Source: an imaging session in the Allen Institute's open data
# Same orientation, different inhibition: visual cortex interneurons in a fidgeting mouse at the start of training

Turn a pattern of stationary stripes through 180 degrees and its orientation is unchanged, although its light and dark bars may trade places. Inhibitory neurons in mouse visual cortex are usually described as broadly tuned cells that pool the activity of their neighbours, so they might be expected to ignore such a turn. In this mouse, more than half of them distinguished one such pair of gratings, and a fifth distinguished another. The stronger distinction lasted as long as the stripes stayed on the screen, and it was twice as large when the animal was restless.

Restlessness mattered in its own right. The mouse hardly ran, yet inhibitory activity rose more when it rocked its wheel by less than a centimetre than when the grating changed. Vision seems to have set which inhibitory cells were favoured, and bodily state how strongly they were driven. This picture comes from one fifteen-minute session in one animal.

## The circuit and the experiment

Inhibitory interneurons control how strongly the excitatory cells of cortex respond. From other work, parvalbumin (PV) cells inhibit cell bodies and follow local excitation closely. Somatostatin (SST) cells inhibit dendrites and favour large, strong stimuli. VIP cells mainly inhibit SST cells, which inhibit them in return. Layer 1 holds further types. How each follows brain state varies with its molecular identity (Bugeon et al., 2022, Nature).

Here all these classes carried the calcium indicator jGCaMP8s, so any assignment of a cell to a class is a guess. The mouse was a twelve-week-old female. Eight planes of primary visual cortex, each 400 µm across and lying 40 to 320 µm deep, were imaged about eleven times a second. They held 594 cell bodies once seven probable duplicates were set aside. Activity is given as the percentage rise in fluorescence over baseline (ΔF/F), and differences in percentage points.

The session was the opening stage of training on a change-detection task, in which a full-field, stationary, square-wave grating turns by 90 degrees and water arrives whatever the mouse does (Garrett et al., 2020, eLife). There were 119 changes, 6 to 12 seconds apart, among four gratings set at 0°, 90°, 180° and 270°, each taken to have stayed on until the next. A drop followed each change by about 0.12 seconds.

The mouse first licked after 72 seconds, drank eagerly and then tailed off, with 537, 186 and 85 licks in successive five-minute periods. On 52 changes she did not lick within three seconds. Nothing in this behaviour shows that she had linked the grating to the water.

## Half the cells separate two gratings of the same orientation

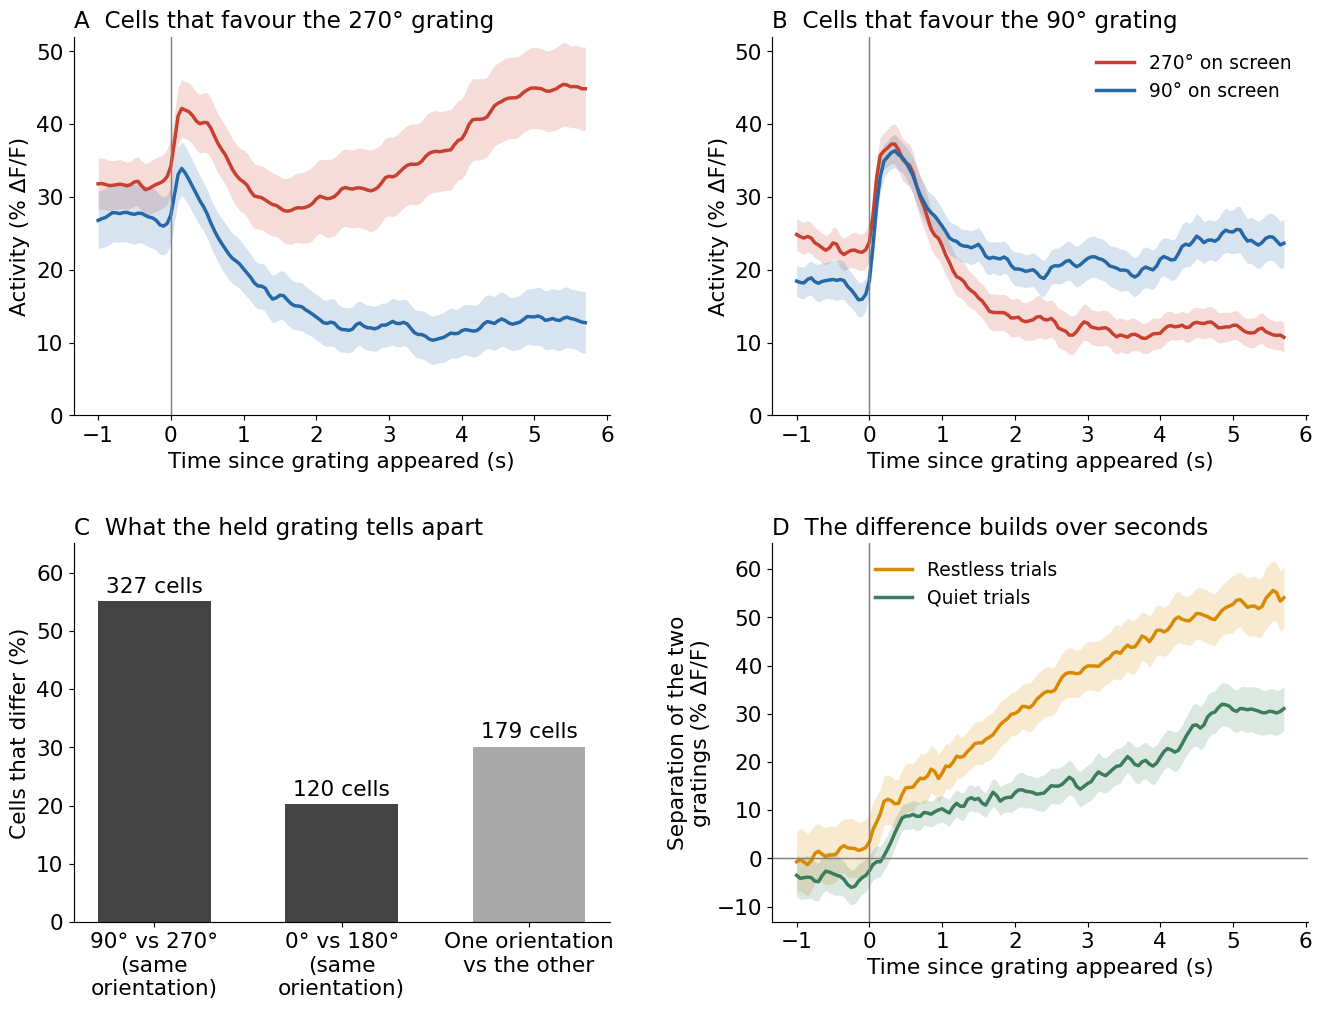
Between 2 and 5.7 seconds after a grating appeared, 327 cells (55%) held different levels of activity under the 90° and 270° versions, with movement and licking allowed for. Shuffled trials usually gave no such cells. The other matched pair, 0° and 180°, divided 120 cells (20%). Orientation itself, with the two versions of each pooled, divided 179 (30%; panel C). Single pairs of perpendicular gratings divided 31 to 44%, so on average a half-turn mattered about as much as a quarter-turn.

The preference was lopsided: 259 cells favoured 270° and 68 favoured 90°. Five seconds in, on trials not used to choose them, the larger group stood at 45% ΔF/F under its favoured grating and 13% under the other. About a fifth of that gap reflects extra movement on the 270° trials. The smaller group stood at 24% and 12% (panels A and B; bands are standard errors). The population identified which of the two was showing on all 59 held-out trials, and any single plane managed at least 55. Orientation could also be read without error.

A general shift in arousal does not account for this, since cells moved in opposite directions and 279 still differed after allowing for the population's overall level. Nor does light from the surrounding mesh of processes, the neuropil: 320 cells differed when it was subtracted in full. The 0° and 180° count is less secure, because the mouse moved more under 0°.

The likeliest explanation is that the half-turn exchanges the positions of light and dark bars. That is an inference, as the displayed images were not available. A small patch of cortex views a small patch of screen, which could lie mostly under a bright bar in one version and a dark bar in the other. Mouse visual cortex also contains domains dominated by responses to light or to dark (Tring et al., 2022, Nature Communications). Interneurons that pool locally could average away their neighbours' varied orientation preferences while keeping this shared bias. In keeping with that, 73 to 86% of the selective cells favoured 270° in every quarter of the field. No finer map appeared: close neighbours were no more alike than chance.

## The distinction persists, and movement enlarges it

Responses to an unchanging image usually adapt, but this difference did not fade. The separation between the two gratings, summed over the two groups of cells, was 19 points at one to two seconds and 44 points at five seconds. It grew in both halves of the session.

Its size depended on the animal (panel D). It averaged 45 points on the more restless half of trials and 22 on the quieter half. The enlargement came mainly from the cells that favoured 270°. On the twelve trials with almost no wheel movement, they sat near 2% ΔF/F under both gratings, while the smaller group kept its preference, at about 12% against 1%. As far as so few trials can show, the majority's preference emerged only when the mouse stirred.

Some of the growth is probably calcium accumulating in the cells. Firing estimated from the fluorescence separated the gratings as widely in the first half second as at five seconds. It sagged in between, and grew about 1.7-fold from that low. The difference thus arrives at once and persists, and the ramp is partly a recovery.

Two mechanisms are plausible. In running mice shown drifting gratings, PV and VIP cells become more responsive over seconds of high-contrast stimulation (Heintz et al., 2022, Nature Communications), and arousal could amplify such a build-up here. Alternatively, the eyes may move with the body, shifting the stripes on the retina and refreshing the input. Head-fixed mice do make rapid eye movements linked to attempted head turns (Meyer et al., 2020, Current Biology). No eye record was available to decide between these.

## Small fidgets recruit nearly the whole population

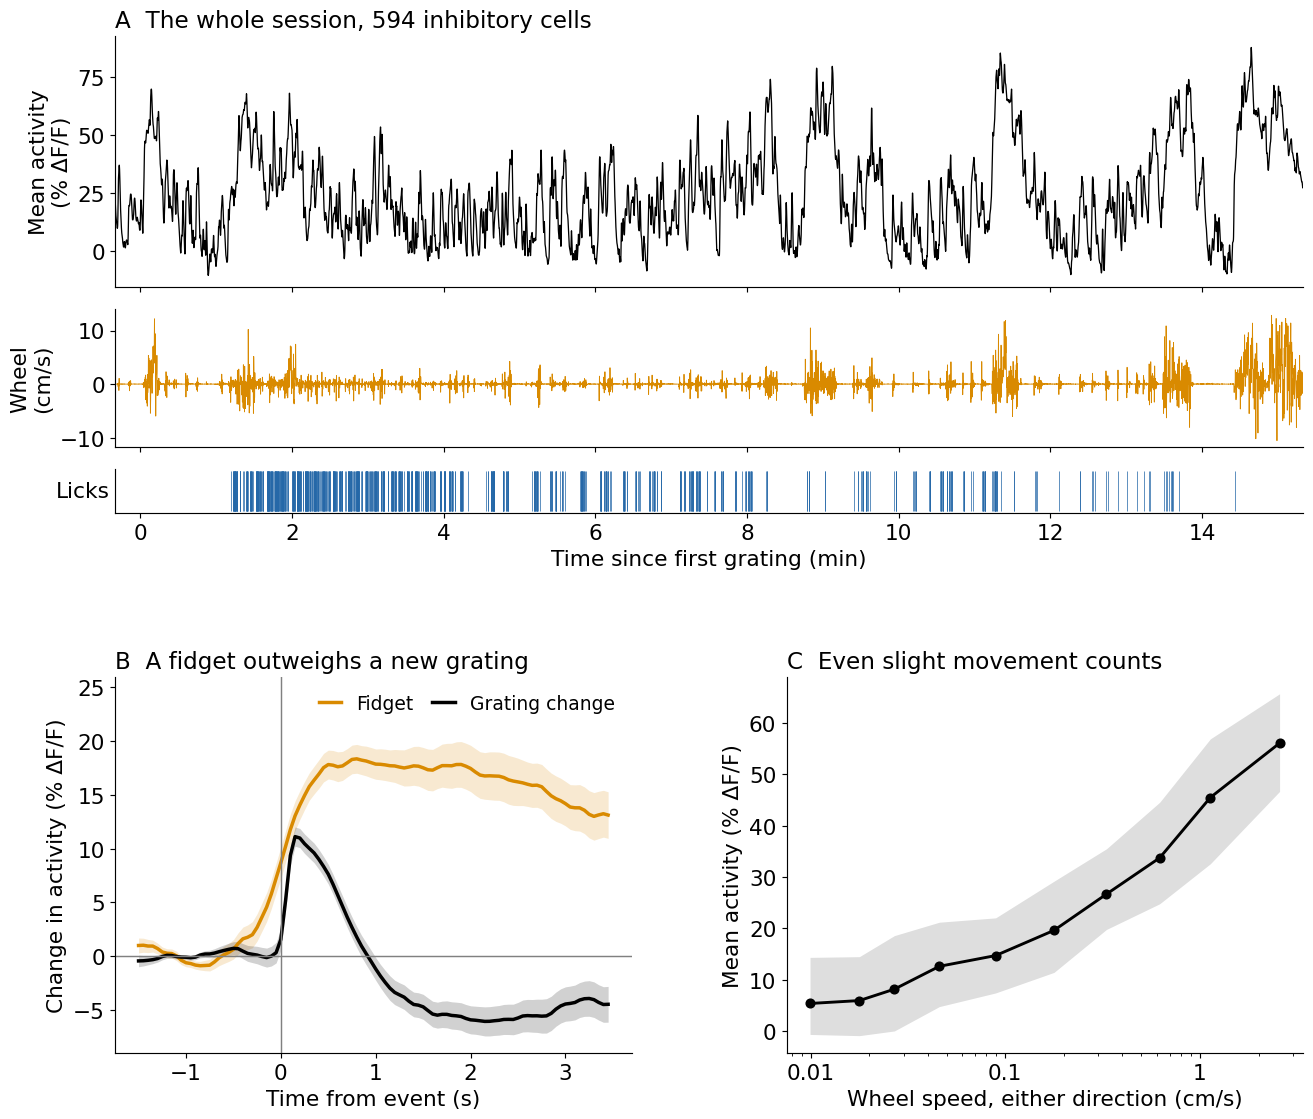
The mouse advanced only about 1.4 metres in the whole session, and exceeded 5 cm/s for 1% of the time. Mostly she sat still or rocked the wheel back and forth. Mean inhibitory activity followed the size of these movements closely, with a correlation of 0.78 against the logarithm of speed in either direction. Against ordinary forward speed the correlation was only 0.27.

In all, 568 cells (96%) rose with movement and six fell. Median population activity was 5% ΔF/F on a motionless wheel, 15% at about a millimetre per second and 46% at about a centimetre per second (panel C; the band spans the middle half of values). Much of the range was therefore covered at speeds that would commonly be scored as sitting still.

The 46 isolated fidgets that followed at least two seconds of stillness make the point most plainly. A typical one moved the wheel 8 mm to and fro over a second and a half, with a net shift under 2 mm. Activity rose after 45 of them, by 18 points at the average peak. A grating change gave 11 points (panel B). The rise began about 0.3 seconds before the wheel registered the fidget, perhaps because posture or arousal changed first. On held-out stretches, wheel movement predicted about 70% of the variance in the population mean. For the median cell it predicted 30%, the gratings 4%, and the two together about 40%.

Licking did not act like other movement. Lick rate was uncorrelated with mean activity (0.01). At equal wheel movement and the same stage of the session, activity was if anything lower, by about a point or less for each lick per second.

Displacement of the brain is an unlikely cause of the fidget response. It should brighten some cells and dim others, whereas 94% remained positively correlated with movement even after full neuropil subtraction. Stripes sliding across the retina are not required either, as far as two events can show: the two fidgets before any grating appeared came with rises of 15 and 24 points.

Running is known to excite PV, SST and VIP cells alike during visual stimulation (Pakan et al., 2016, eLife), and cholinergic and noradrenergic input to cortex fluctuates even in quiet wakefulness (Reimer et al., 2016, Nature Communications). The fidgets probably mark brief surges of such input. Arousal and movement cannot be separated here.

## Each change brings a short burst and a long dip

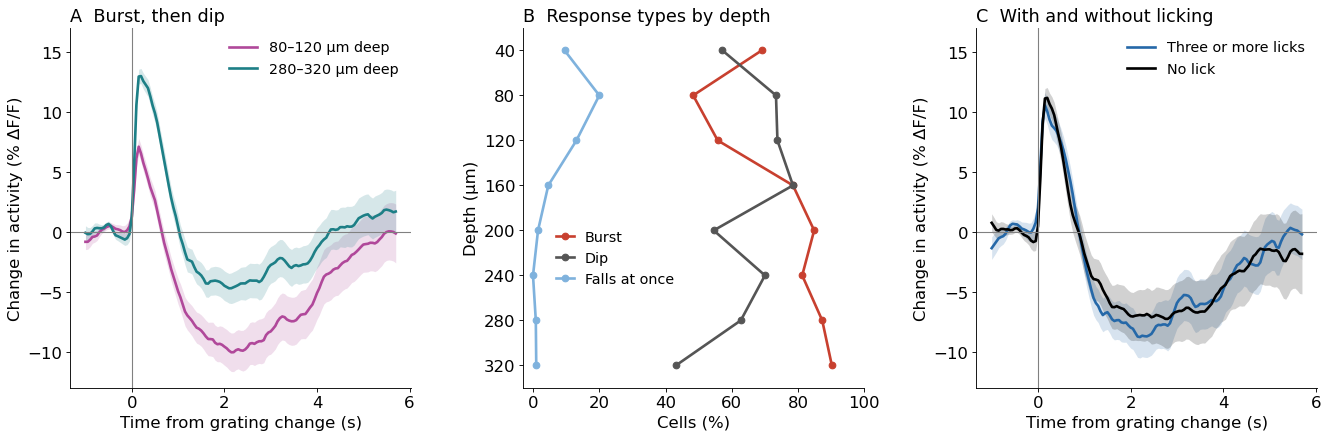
Activity began to rise 30 to 50 milliseconds after the logged change, before the water was released, and peaked at about 0.15 seconds. This burst involved 459 cells (77%) and was about as large when the wheel was still. By 0.9 seconds the population had fallen below its starting level. It reached a low of six points down near two seconds and recovered by about five. In all, 374 cells (63%) dipped, and estimated firing roughly halved around one second after the change. A new stimulus thus left the inhibitory population less active for far longer than it excited it.

The balance shifted with depth. At 280 to 320 µm, 89% of cells burst, with a median rise of 11 points over the first half second and a later dip of four. At 80 to 120 µm, 52% burst, the median rise was three points and the dip nearly ten. The shallowest plane, in layer 1, broke the trend, with 69% bursting. Full neuropil subtraction reduced the number of bursting cells to 361 but kept this pattern.

Thirty cells fell within the first half second, and 24 of them lay in the top 120 µm. They were among the most closely tied to movement, with a median correlation of 0.61 against 0.43 for all cells.

Drinking is not needed for the dip, which was seven points without licks and eight with three or more (panel C). Nor did the mouse freeze, since average wheel movement was unchanged. Compared with moments between changes that had similar prior activity and movement, the dip was still seven points. In the 23 wholly still trials it was two to five points deeper than stillness alone would predict, depending on the comparison. Part of the dip may therefore be an interruption of activity that movement is sustaining.

The deep burst probably reflects fast feedforward excitation of PV cells, among others. The superficial cells that rise with movement and fall with a new grating resemble VIP cells, which are suppressed by high-contrast gratings (Millman et al., 2020, eLife). Because every change was rewarded, a contribution to the dip from the valve's sound or the arrival of water remains possible.

## A minority bursts strongly and escapes the dip

Fifty-one cells (9%), scattered through all eight planes, were still above their starting level 1.5 to 3 seconds after a change. Their burst was about three times that of the dipping cells, and much of the lasting signal is probably its calcium tail. Their estimated firing rose nearly fivefold in the first half second. At 1.5 to 3 seconds it was only about 30% above its starting level, while that of the dipping cells was a third below.

They differed from the dipping majority in other ways too. Their median correlation with movement was 0.21, against 0.48. Half distinguished the two orientations, against a quarter of the dipping cells. For them the gratings predicted more of the variance than movement did, 16% against 10%, reversing the usual order. Forty-four of the 51 were less active before the first grating than during equally quiet periods with a grating present.

Many could be SST cells, which prefer large, high-contrast patterns and inhibit other interneurons, though probably not those in layer 1, where SST cell bodies are rare. Their strong burst could start the dip in the rest. This is a guess from opposing time courses, and no connection between the groups was measured. They may also be one end of a continuum.

## The previous grating lingers in calcium, but its firing pattern ends quickly

Two to three seconds after a change, the population's fluorescence still revealed whether the preceding grating had been 90° or 270° on 55 of 59 held-out trials. The trace was a fading copy of the earlier pattern. It halved in 0.8 seconds and was about a fifth of its original size at two to three seconds, much as slow clearance of calcium would leave it.

In estimated firing, the old pattern was gone within half a second. Over the next half second it was slightly reversed, at about a sixth of its former size. The cells thus seem to drop the pattern when the screen changes. The reversal could be adaptation in cells that had just been active, or an error in estimating firing from calcium.

The burst may depend modestly on the wait, as recovery from adaptation would predict. It averaged about eight points after a grating had been held for less than 6.6 seconds, and 10.5 after more than eight seconds, but the gap was smaller and uncertain at the peak itself. The burst stayed between about eight and ten points across the session while licking dwindled almost to nothing. It showed no sign of growing as pairings with water accumulated.

## Almost no cell is indifferent, and a few come alive without the gratings

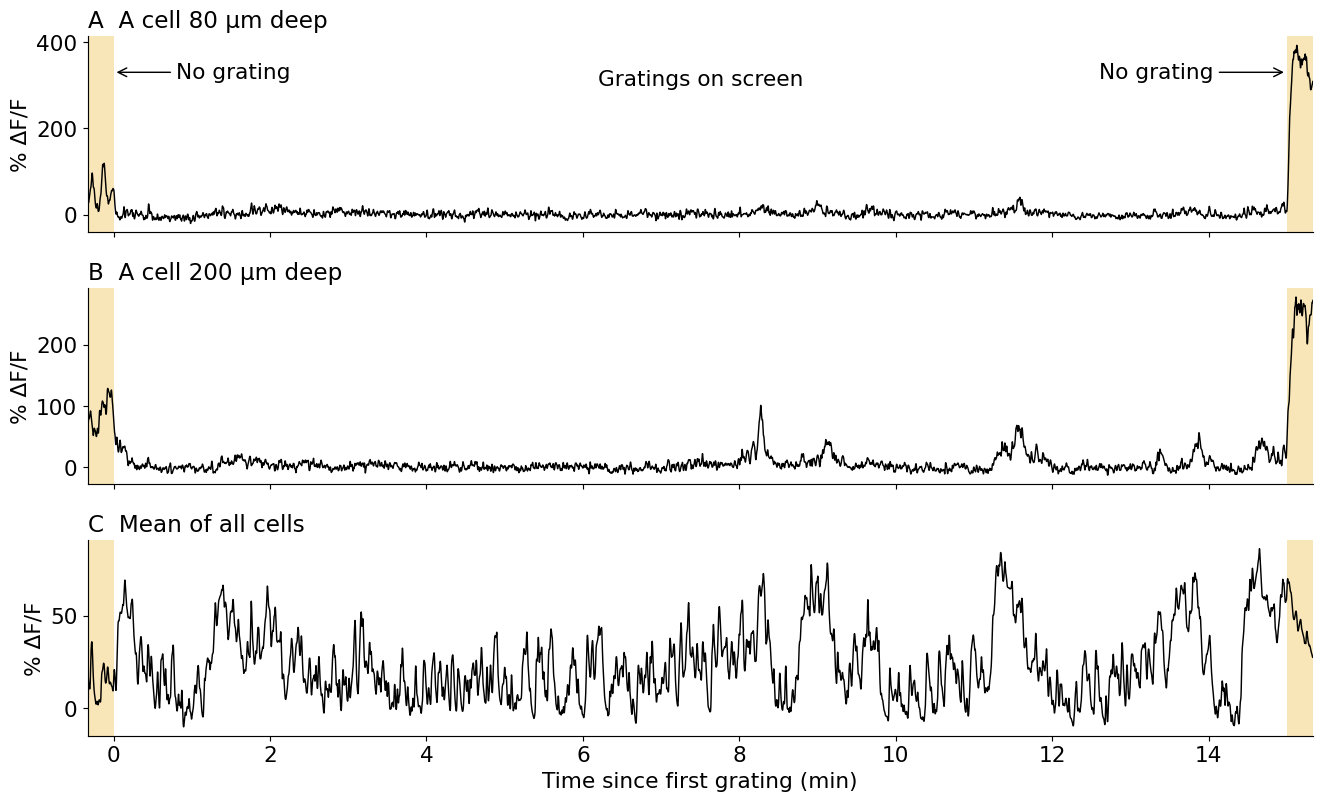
Only three cells showed neither a response to changes nor a preference among gratings, and all three followed movement. With full neuropil subtraction the number unresponsive to gratings was 16, still only about 3%. Cells that never fired may have escaped detection altogether.

The most unusual cells revealed themselves in the twenty seconds at either end of the recording, when no grating was logged and the screen was presumably blank. One, 80 µm deep, averaged 2% ΔF/F through fifteen minutes of gratings. Within about two seconds of their end it was climbing steeply, and it then held near 350%. Another, at 200 µm, went from 5% to 245%. The population as a whole was declining at that time.

The mouse was moving vigorously then, but vigorous movement in front of a grating lifted these two cells to only 8% and 15% on average. Both had also been active before the first grating, at 56% and 86%, when she was nearly still. In all, eight cells more than doubled their highest fifteen-second average from the grating period, and six of them lay in the top 80 µm. No cell did so during comparison bouts of strong movement with the stripes present. Only the first two were strongly active before the gratings as well, so the others may also need movement.

The two clearest cells behave as though any of the gratings held them under continuous inhibition, with little weakening over a quarter of an hour. They may be extreme examples of contrast-suppressed VIP cells. The gratings began and ended only once, so they are case reports. They do suggest that an interneuron which looks nearly inactive during a task can be under strong visual control.

## What this suggests about the circuit

At the start of training, inhibitory activity in this patch of cortex was far from a steady background. Its overall level followed slight movements. Each new grating briefly excited it, most strongly at depth, and then lowered it for seconds, most strongly near the surface. As it recovered, it held a pattern specific to that particular grating, beyond its orientation, and most clearly so when the mouse stirred.

The task treats the 90° and 270° gratings as the same orientation, but the excitatory cells here, which were not recorded, may have received quite different inhibition under each. Whether training removes that difference, as the mouse learns that only the change matters, is a question for later sessions.

